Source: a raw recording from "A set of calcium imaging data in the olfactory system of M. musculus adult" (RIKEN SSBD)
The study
The authors use in vivo two-photon calcium imaging at several levels of the adult mouse olfactory system (sensory neuron cell bodies, their axon terminals in glomeruli, mitral/tufted cells) to compare activity during nasal airflow and during odors at several dilutions.

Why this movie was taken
It is one of many recordings, here a valeraldehyde 1:100 trial (odor and dilution inferred from the file label) in a living, tracheotomized mouse. GCaMP3, brighter when calcium rises, reports mitral/tufted cells of the olfactory bulb, inferred to be dendrites in glomeruli. Artificial sniffing is inferred at one cycle per 0.6 s. Both panels show the same 290 x 24 µm strip, 0.66 µm per pixel. Top: fluorescence in gray. Bottom: dF/F against the mean of 48-53 s, blurred; black no change, red +30%, yellow +80%, white +150% or more, blue -25%, cyan -50%. There are 279 frames, 0.100 s apart, each the mean of 3 scans, covering 48.0-75.8 s of an 81 s recording. Odor exposure lasts 12 s; its time is not recorded, and onset near 55 s is only inferred from sampled trials of the series. There is no breathing trace and no motion or bleaching correction; the detector offset is not subtracted. The narrow strip shows only part of any structure.

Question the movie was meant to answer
Does calcium in this strip change during odor exposure or with the sniff cycle, and if so when, where and in which direction?

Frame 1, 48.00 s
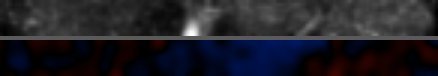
Mitral and tufted cells carry odor information out of the olfactory bulb, and this strip probably crosses their apical dendritic tufts in a few neighboring glomeruli. It is known from other work that sensory axons expressing one receptor type converge on a glomerulus and release glutamate onto these tufts. Calcium then enters through glutamate receptors and voltage-gated channels, while periglomerular and other interneurons provide inhibition. GCaMP3 reports the net result with a lag of tenths of a second. Airflow alone can drive some sensory neurons, so glomeruli may already follow the artificial sniff before valeraldehyde tests whether they are excited, suppressed or unaffected.

At this point, probably before odor, the dendrites are near their resting calcium level. Dim, diffuse neuropil fills most of the strip, crossed by a thin oblique process and interrupted by darker gaps. The brightest structure, about 10 µm wide and cut by the strip edge, could be a tufted cell body or a thick dendrite; its brightness may reflect indicator content rather than activity. Beside it, a patch of neuropil roughly 50–60 µm across, plausible for one glomerulus, sits modestly below its own 48–53 s mean, while other areas scatter weakly around theirs. That dip could be the trough of a sniff-locked rhythm, but a single frame cannot separate this from slow drift or tissue movement.

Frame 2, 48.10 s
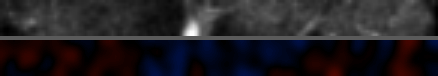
The mitral/tufted dendrites remain near resting calcium, with no event that stands out from frame-to-frame scatter. The glomerulus-sized patch that was below its own mean has moved most of the way back within 0.1 s, leaving only faint, broken deficits. The bright soma or thick dendrite and the oblique process stay in place, so a large tissue shift is unlikely, although a small shift in depth could still change the signal.

A deficit shared across the whole patch and fading this quickly could be the start of a sniff-driven rise: sensory axons would release glutamate and calcium would enter many dendrites of one glomerulus together. GCaMP3 can begin to brighten within about 0.1 s, so the speed does not exclude this. One step of this size could equally be noise, however. A sniff rhythm would have to bring the same patch down again about 0.6 s after the first dip, and repeatedly thereafter.

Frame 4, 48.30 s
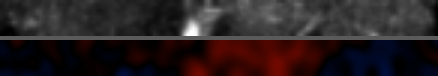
The mitral/tufted dendrites beside the bright soma or thick dendrite now appear to be gaining calcium together. The glomerulus-sized patch that began below its mean passes slightly above it at 48.2 s and, at 48.3 s, stands roughly 10% above it across some 70 µm. Several successive steps in one direction make single-frame noise a weaker explanation. The neuropil on either side of the patch stays within about 3% of its mean, so a brightness change shared by the whole strip does not explain the rise.

One glomerulus receiving a shared volley of sensory-axon glutamate would behave this way, and before the inferred odor onset the likely drive is airflow. Trough to high point in about 0.3 s fits half of a 0.6 s sniff cycle, though a slight depth shift remains possible. The neuropil beyond the oblique process sits 1–3% below its mean, no more than its usual frame-to-frame scatter, so it gives no evidence of lateral inhibition. The rhythm reading now needs this patch to fall again by about 48.6 s.

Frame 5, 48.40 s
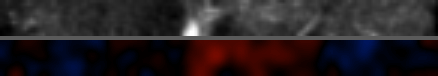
The calcium rise in the mitral/tufted patch has stopped growing and is starting to weaken, unevenly. The neuropil toward the oblique process loses roughly 40% of its gain within 0.1 s, while the dendrites beside the bright soma or thick dendrite hold theirs, roughly 10% above their mean. The high point therefore probably falls around 48.3–48.4 s. This would fit sensory-axon glutamate release having passed its peak, with pumps and exchangers starting to clear calcium from the dendrites. GCaMP3 releases calcium more slowly than it binds it, so its signal should lag that clearance.

The uneven fading could mean that dendrites of different cells, or of two adjoining glomeruli, follow the airflow with different timing, but a difference this small and brief could also be scatter. The neuropil beyond the oblique process is still only 2–5% below its mean, too little to separate from scatter, so neither inhibition nor another sniff phase need be invoked there.

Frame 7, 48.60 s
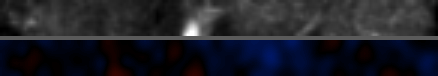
The mitral/tufted dendrites have now lost the whole of their shared calcium rise, and the patch is back below its mean about 0.6 s after its first dip, as the sniff reading required. The neuropil toward the oblique process reaches its mean by 48.5 s, while the dendrites beside the bright soma or thick dendrite keep a weak remnant. By 48.6 s most of the patch is slightly below its mean, by about 3–8%. Sensory-axon glutamate release has probably lapsed between inhalations, with calcium extrusion and perhaps periglomerular inhibition completing the fall.

One cycle does not establish a rhythm. The drop within about 0.2 s is within reach of GCaMP3, whose measured off-rate of about 5 per second at body temperature gives a half-time near 0.13 s (PMC4630588), so its speed does not argue against calcium. A small rhythmic depth shift remains an alternative, although the visible structures hold their positions. The neuropil beyond the oblique process is within scatter of its mean. A second rise peaking near 48.9–49.0 s would strengthen the sniff reading.

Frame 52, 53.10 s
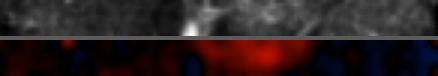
The mitral/tufted dendrites in this patch are still cycling between lower and higher calcium, in step with the artificial sniff. The patch slips from slightly above its mean at 52.5 s to a trough 5–8% below it at 52.8 s, then climbs to about 10–20% above it by 53.1 s. Those times match the earlier trough and rise after whole numbers of 0.6 s cycles, and the cycles between them keep a period of 0.60 s, so the rhythm has kept its phase for over four seconds. Sensory axons are probably releasing glutamate with each airflow pulse, before the inferred odor onset.

The rise is confined to about 70 µm between the bright soma or thick dendrite and the oblique process, plausibly one glomerulus, while both structures stay put to within about half a micrometre. That weakens the motion explanation without excluding depth shifts. The higher peak than at 52.5 s is one cycle's difference and probably ordinary variation, since peaks over these seconds range from about 2 to 13%. The neuropil on both sides shows little or no cycle of its own, so airflow drives this glomerulus selectively and leaves no sign of inhibition next door.

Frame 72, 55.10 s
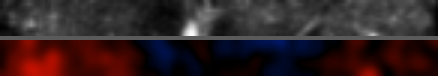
Mitral/tufted dendrites at the end of the strip, on the far side of the bright soma or thick dendrite from the rhythmic patch, have abruptly gained calcium. Their neuropil was at or slightly below its mean at 55.0 s. By 55.1 s it is raised across about 90 µm, most strongly in a 30 µm core at very roughly 20–25%. Coming near the inferred onset, this could be the first valeraldehyde response, with sensory axons driving a different glomerulus. A weaker rise beyond the oblique process could be a second responding site.

The central patch keeps its sniff phase, with a trough near 54.6 s, a peak near 54.9 s and a fall below its mean again by 55.1 s. That peak is weaker than at 53.1 s, which may be cycle variation. Since the flanks rise as the centre falls, a strip-wide brightness change is unlikely, but lateral inhibition is not needed to explain the fall. The flank rise is one frame old, so it must persist or recur at later sniffs to count as an odor response.

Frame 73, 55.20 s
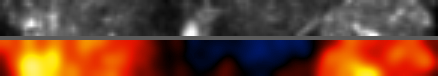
The mitral/tufted dendrites in both flanking regions are now strongly excited, probably by the first valeraldehyde-laden sniff. Within 0.1 s, the core at the far end goes from about 20% to roughly 70–100% above its mean, and the surrounding neuropil reaches about 30–50%. Beyond the oblique process, another region about 80 µm wide rises from near baseline to 30–60%, strengthening the case for a second site. Both far exceed the airflow rhythm, and the same structures brighten in place, so motion is an unlikely cause.

Sensory axons with valeraldehyde-sensitive receptors are probably releasing glutamate together in at least two glomeruli, opening calcium entry across their tufts. Hot spots within each region may be thicker or better-labelled dendrites.

The central patch between them is only about 5% below its mean, where its own rhythm predicts a trough at 55.2 s, so inhibition is not yet shown. Its next peak, due near 55.5 s, will test whether odor suppresses it.

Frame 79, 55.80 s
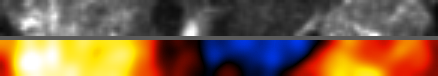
The mitral/tufted dendrites in the two flanking regions now follow the odor sniff by sniff, while those in the central patch have lost their rise. Calcium in both flanks peaks near 55.4 s, falls until 55.6–55.7 s and climbs again by 55.8 s, as a new valeraldehyde-laden sniff 0.6 s after the first would predict. The far-end tufts keep about 60–90% of extra signal between pulses, and parts of their core then reach about 150%. Those beyond the oblique process fall further, to about 25–50%, before starting to recover. Slow GCaMP3 decay probably helps the far-end pulses add up, but the regions may also differ in sensory input or inhibition.

The central patch misses its peak due near 55.5 s and sinks to roughly 10–15% below its mean, close to 20% in places, deeper than its earlier troughs of 5–10%. This now favors odor-evoked suppression. Periglomerular or short-axon cells recruited by the active neighbors could cause it, but a loss of sensory drive is at least as plausible: in anesthetized and awake mice, suppressed mitral/tufted calcium nearly always came with reduced glutamate onto the same glomerulus (PMC8059884). The soma or thick dendrite and oblique process stay in place to within about a micrometre, arguing against motion.

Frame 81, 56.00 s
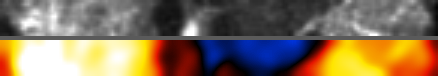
The second odor sniff carries the far-end mitral/tufted dendrites to a higher calcium level than the first, but the tufts beyond the oblique process to a lower one, so the two regions already diverge. At the far end most of the gain is made by 55.9 s with little more by 56.0 s; the core near 150% widens until much of it reaches the display limit, and the surrounding tufts reach about 110–145%, against roughly 90% at the first pulse. This supports repeated sensory-axon glutamate release on top of calcium and GCaMP3 signal that had not yet cleared. Beyond the oblique process the average peak is about 68%, against 80% at 55.4 s, although it too started from an uncleared remnant. Its second volley therefore adds less calcium than its first, an early sign of adaptation or of inhibition recruited by the first.

The central dendrites stay about 10–13% below their mean, although their airflow rhythm would put them at or slightly above it by 56.0 s. The deficit is slightly shallower than at 55.8 s, so a weak sniff-driven input may remain beneath the suppression, or light may spill in from the bright neighbors. The unsubtracted offset could understate the fall in this dim neuropil. Their next peak, due near 56.1 s, will test this again.

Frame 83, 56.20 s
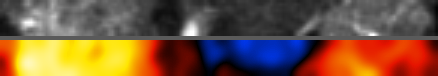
The flanking mitral/tufted dendrites are clearing calcium between odor sniffs, while the central patch misses a second expected rise. Both flanks fall through 56.1 and 56.2 s, in the same phase as their decline after the first odor pulse. The far-end tufts drop to roughly 80–120% above their mean, and those beyond the oblique process to about 25–55%. Lapsing sensory-axon glutamate release and calcium extrusion probably explain the fall, with slow GCaMP3 leaving a large remnant. The far-end core had reached the display limit, so its true loss may be larger than it looks.

The central dendrites stay roughly 7–15% below their mean at 56.1 s, and near 20% in places, where airflow alone had driven a peak. The weak recovery noted at 56.0 s did not grow, so a surviving sniff input must be small for most of the patch. Two missed peaks strengthen odor-evoked suppression, although interneuron inhibition and weaker sensory-axon input remain indistinguishable. A small spot near the bright soma or thick dendrite stays slightly above its mean, so the suppression is not uniform.

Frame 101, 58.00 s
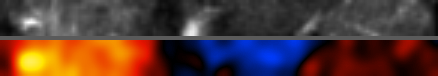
The valeraldehyde response of the mitral/tufted dendrites is adapting while the odor probably continues, and the two flanking regions adapt unequally. Successive sniff peaks in the far-end core fall only gradually, averaging about 137% at 56.5 s, 127% at 57.1 s and 109% at 57.7 s. Beyond the oblique process the collapse is abrupt: after 68% at the second sniff, the third reaches only about 35% and the next two 20–23%, with troughs near 10%. Both regions still rise with the sniff.

Sensory-neuron adaptation, presynaptic inhibition of axon terminals or growing interneuron inhibition could each explain this. Bleaching alone would not fit such unequal loss.

The central dendrites remain about 10–20% below their mean throughout. A faint sniff modulation survives, about a quarter of its earlier size: they rise by some 5% toward 57.9 s, where airflow alone would have peaked, without approaching the mean. Since the dark gap beside the far-end tufts also flickers with each odor pulse, part of this may be light spilling from the neighbors. The suppression is sustained even as the neighbor beyond the oblique process weakens, so it does not simply scale with that excitation.

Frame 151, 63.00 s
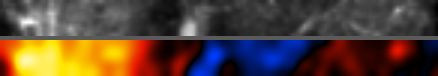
The mitral/tufted dendrites have settled into a sustained but uneven odor response, and the central patch's weak sniff rhythm becomes clearer near the end. At the far end adaptation is not one-way: core pulses dip to about 90% on average near 58.3–58.9 s, recover to about 114% at 60.7 s and stand near 100% at 62.5 and 63.1 s, with troughs of 52–69%. The pulses themselves keep nearly the same size, so sensory axons still deliver each volley. Beyond the oblique process, pulses of only about 12–22% remain, apart from a persistently raised spot that may be a dendritic branch.

The central patch stays suppressed, near 10–15% below its mean with only faint modulation, until 62.4 s. It then comes to within 5% at 62.7 s, where airflow alone would have peaked, and sinks again by 63.0 s. This could be partial relief from inhibition or recovering sensory input. However, the soma or thick dendrite, back near its first position and dimmer from 61.5 s, shifts again by about 1–2 µm at 62.5–62.7 s, so tissue movement could have produced part of that step. Its paired flanking gain and deficit are probably motion too.

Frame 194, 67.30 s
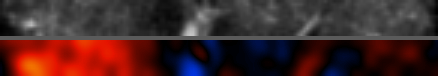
The mitral/tufted dendrites appear to have received their last odor-driven volley, and the central patch is released. The far-end tufts still pulse at 66.7 s, with the core near 85–110%. They then fall steeply until 67.0 s and miss the rise due at 67.1–67.3 s, ending near 20–45%. At 63.0 s, almost the same sniff phase, the core was near 95–110%. A missed rise about 12 s after the first response fits valeraldehyde ending. Sensory-axon glutamate release has probably dropped, leaving residual calcium. Tufts beyond the oblique process lose their last weak pulses of under 10% and return to scatter around their mean.

Since 63.0 s the central dendrites had followed the sniff weakly while suppressed, peaking each cycle about 4–6% below their mean and sinking to about 12%, roughly half the pre-odor swing. In the last cycle the peak near 66.8 s barely appears, as the tissue drifts back by about a micrometre. At 67.3 s the deficit lifts from about 10% to nearly zero within 0.1 s, as their airflow-driven rise would begin. This could be release from inhibition or recovering sensory input, and its coincidence with the missing odor pulse ties the suppression to valeraldehyde. A peak near 67.5 s would support it; small shifts at the bright structures keep motion possible.

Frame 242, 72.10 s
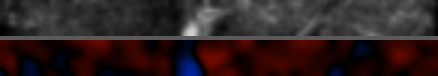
The mitral/tufted dendrites in the central patch have not merely recovered but briefly overshot, and the strip has since settled close to its state before valeraldehyde. The patch jumps to about 19% above its mean at 67.5 s, then peaks near 17 and 13% on the next two sniffs, with troughs at or above the mean instead of below it; pre-odor peaks were 2–13%. Over roughly two to three seconds this excess fades. It could be rebound from inhibition in the dendrites or a rebound in the sensory neurons, and a tissue shift of about 2 µm between 67.8 and 70.2 s may add to its later part, though not to the first peak.

The airflow rhythm itself is fully back, with about its old amplitude and phase: peaks of 16% at 71.7 s and a new rise at 72.1 s from a dip at 72.0 s. The suppression was therefore reversible, not bleaching or damage. At the far end the core halves within about 0.3 s of its last peak, but a tail of 10–25% lasts until about 69 s, with only faint ripples instead of pulses, before it rejoins scatter. Tufts beyond the oblique process also return to their mean. The soma or thick dendrite is back near its first lateral position by 71 s yet dimmer, so its lasting deficit points to a depth shift, bleaching or lower calcium.

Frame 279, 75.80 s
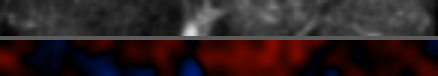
The mitral/tufted dendrites in the central patch are still driven by airflow as the movie ends, more than eight seconds after odor drive appeared to stop, but with dwindling and variable strength. Their peaks fall from about 11% above the mean at 72.8 s to about 7% near 73.4, 74.0 and 74.6 s. At 75.2 s, close to the time the rhythm predicts, they rise only to about 2% from a trough of 6% below it. They then sink to about 7% below their mean at 75.5 s and recover to roughly 10% above it by 75.8 s. The rhythm therefore keeps its period of about 0.6 s; one sniff simply delivered a weak input, or the dendrites answered it weakly.

Both flanking regions stay within scatter of their mean, so neither odor response has returned. The deficit at the bright soma or thick dendrite deepens and eases with the patch, as its brightness also did before odor, and the oblique process changes outline slightly. This could mean the soma belongs to the same glomerulus, but small depth shifts, perhaps from the animal's own breathing, may contribute. Overall, this strip supports sniff-locked odor excitation in two regions and reversible suppression between them, with the inhibitory or sensory cause unresolved.

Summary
Mitral/tufted dendrites receive glutamate from sensory axons in glomeruli, while interneurons can restrain them; GCaMP3 shows the net calcium result with a lag. Before odor, a central patch about 70 µm wide, plausibly one glomerulus, rose and fell by about 7% with a steady 0.60 s period, probably driven by airflow. At 55.1–55.2 s, dendrites in two flanking regions gained calcium abruptly. At the far end the second sniff added to the first, and the core reached about 150% or more above its mean (display limit). Beyond the oblique process the second pulse was already smaller (about 68 against 80%) and the fourth only about 23%. Meanwhile the central patch missed its expected rises and sank 10–15% below its mean, near 20% in places, keeping only a faint rhythm that grew clearer after 62.6 s. Far-end pulses continued until about 66.7 s, and the next was missing, so odor drive had probably ended. Within a cycle, at 67.3–67.5 s, the central patch was released and overshot to about 19%, then settled back to its airflow rhythm, which weakened but persisted to 75.8 s. The far-end signal halved in about 0.3 s and then faded over two to three seconds.

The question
Yes: calcium changes during the probable odor period, in both directions. The two flanking regions rise from 55.1–55.2 s, and the central patch falls from about 55.5 to 67.2 s. Sniff locking is clear at the far end from about 55.2 to 66.9 s, with almost none before or after, and present but small beyond the oblique process. In the central patch it is clear before and after odor and strongly reduced during it. Three repeat trials of the same field show the same excitation, suppression and release, with onsets within about 0.3 s, so the pattern is not one trial's accident. Attribution is only partial: odor timing and breathing were not recorded, no blank trial was examined, tissue shifts of 1–3 µm occur during and after odor, and the cause of the suppression is unresolved.

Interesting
1. The patch that follows airflow is the one suppressed during odor, and it overshoots when odor ends. This happens in all four trials. It could mean inhibition recruited from elsewhere, or valeraldehyde lowering the sensory axons' own airflow response; in other work suppressed mitral/tufted calcium nearly always came with reduced glutamate (PMC8059884). Suppression: sure; overshoot: fairly sure; cause: unsure. Imaging the sensory terminals alongside the dendrites, then blocking GABA receptors, would separate these.

2. The excited regions adapt unequally: the one beyond the oblique process loses most of its response by the third or fourth sniff, in every trial. At the far end, peaks and troughs both sink late in the odor while the pulses between them keep their size, so a sustained component may fade beneath a stable sniff-driven one. Unequal adaptation: sure; two components: moderately. Several dilutions, with sensory-axon imaging, would test this.

3. The far-end core's decline after its last pulse has a fast part and a tail with a time constant of one to two seconds, much longer than GCaMP3's own calcium release, whose half-time is near 0.13 s at body temperature (from the off-rate in PMC4630588). Lingering odor or persistent dendritic firing could explain it. Tail: fairly sure; cause: unsure. Recording odor concentration and mitral/tufted spiking would tell.

